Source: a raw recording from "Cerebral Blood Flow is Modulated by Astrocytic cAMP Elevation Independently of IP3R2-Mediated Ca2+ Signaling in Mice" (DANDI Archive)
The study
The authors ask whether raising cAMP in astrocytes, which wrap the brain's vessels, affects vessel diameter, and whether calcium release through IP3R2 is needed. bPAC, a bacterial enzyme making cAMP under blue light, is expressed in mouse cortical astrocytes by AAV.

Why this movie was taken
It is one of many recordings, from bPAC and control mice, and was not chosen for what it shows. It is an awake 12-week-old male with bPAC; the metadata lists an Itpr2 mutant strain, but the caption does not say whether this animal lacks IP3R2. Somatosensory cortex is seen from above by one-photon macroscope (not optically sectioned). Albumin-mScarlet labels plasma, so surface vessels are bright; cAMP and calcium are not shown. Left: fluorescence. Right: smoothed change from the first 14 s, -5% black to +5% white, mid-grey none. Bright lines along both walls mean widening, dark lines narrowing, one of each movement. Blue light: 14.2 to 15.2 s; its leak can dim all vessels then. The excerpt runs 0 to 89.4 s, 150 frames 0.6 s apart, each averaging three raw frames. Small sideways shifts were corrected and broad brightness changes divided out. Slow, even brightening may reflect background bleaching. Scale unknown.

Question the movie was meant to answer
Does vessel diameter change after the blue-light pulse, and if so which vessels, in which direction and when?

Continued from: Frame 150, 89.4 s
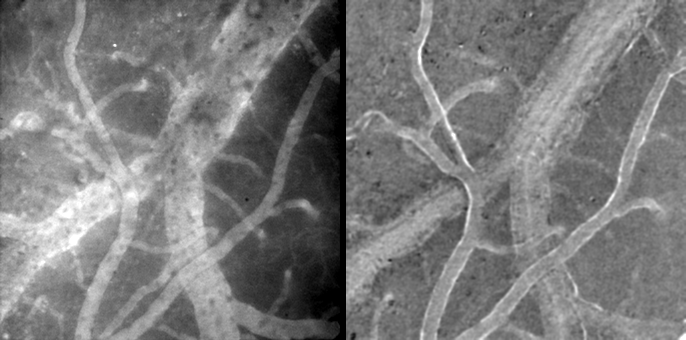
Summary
Smooth muscle sets pial arteriole calibre and so cortical blood flow, while veins follow more passively. Astrocytes border these arterioles from below, and bPAC lets blue light raise their cAMP. Before the light, the arterioles wavered together by about 5% either way with a rhythm near 2.6 s, probably from pulsation or breathing. After the pulse at 14.2 to 15.2 s, that wavering continued around resting calibre until the arterioles widened together at 19.8 s. Average widening was about 4% from 19 to 25 s, 7% from 25 to 31 s with peaks above 9%, and 7% again from 36 to 41 s; it then stayed near 3%, with troughs at or below rest, until about 69 s. It fits smooth muscle relaxing and slowly regaining tone. The arterioles ran 2 to 3% narrow from 74 to 78 s, then widened again from 86.4 s to about 12% at 89.4 s, perhaps through arousal. The draining vein brightened inside its lumen and several times narrowed by 1 to 2.5% for a few seconds, with no convincing dilation.

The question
Partly answered. Diameter does change after the pulse: both long arterioles and several side branches dilate from about 5 s after light onset, most strongly until about 27 s, with a weaker remainder to about 55 s. Paired bright lines at 25.2, 28.2 and 37.2 s show this; the near-rest frames at 34.8, 49.2 and 58.2 s are troughs of the fast rhythm. Late mild narrowing is within pre-light lows, and venous dilation is unproven. The cause is not settled: the baseline is only 14 s, and the dilation at 89.4 s is stronger without a new pulse. In two control recordings of the same dataset an arteriole widened by 11 to 15% within about 3 s of the light and returned within about 10 s, without lasting dilation, whereas a second recording from this mouse shows about 20% widening from roughly 20 s onward. In two other bPAC mice the vessels examined showed little or no lasting widening. The sustained part therefore looks more than a response to light alone, which can itself dilate arterioles in mice without light-sensitive proteins (PMC5290324), but few animals are compared, and IP3R2's role cannot be judged here.

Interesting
First, the draining vein narrows and brightens at 5.4 to 7.2, 25 to 28, 58 to 62, 79 to 80 and 86 to 87 s, before or as the arterioles widen; it then dims and regains width. Arterial expansion displacing venous blood would give the opposite order. Locomotion in awake mice lowers haemoglobin early in draining and meningeal veins (PMC11931294) and constricts most dural vessels (PMC4181491), so body movement may squeeze this vein and expel red cells that absorb the plasma signal. My confidence is moderate, because refocusing could mimic it. Recording movement with depth-resolved imaging of both walls would test it.

Second, the vein develops a brighter core, sometimes split into parallel strands (43.2, 54.6 s). Streams from tributaries may differ in red-cell content, but veins in control recordings also brighten most at their centre, so background bleaching may explain much of it and a link to cAMP is weak. Separately, one coiled branch end fills with plasma signal at 12.6, 15.0 to 15.6 and 66.0 to 67.2 s, probably as red cells briefly fail to enter. Labelling red cells would test both.

Third, the late dilation (86.4 to 89.4 s) shows that spontaneous state changes may rival the post-light response. The widening is likely real, its origin unknown. Recording pupil, whisking and locomotion, with sham pulses and longer baselines, would test this.

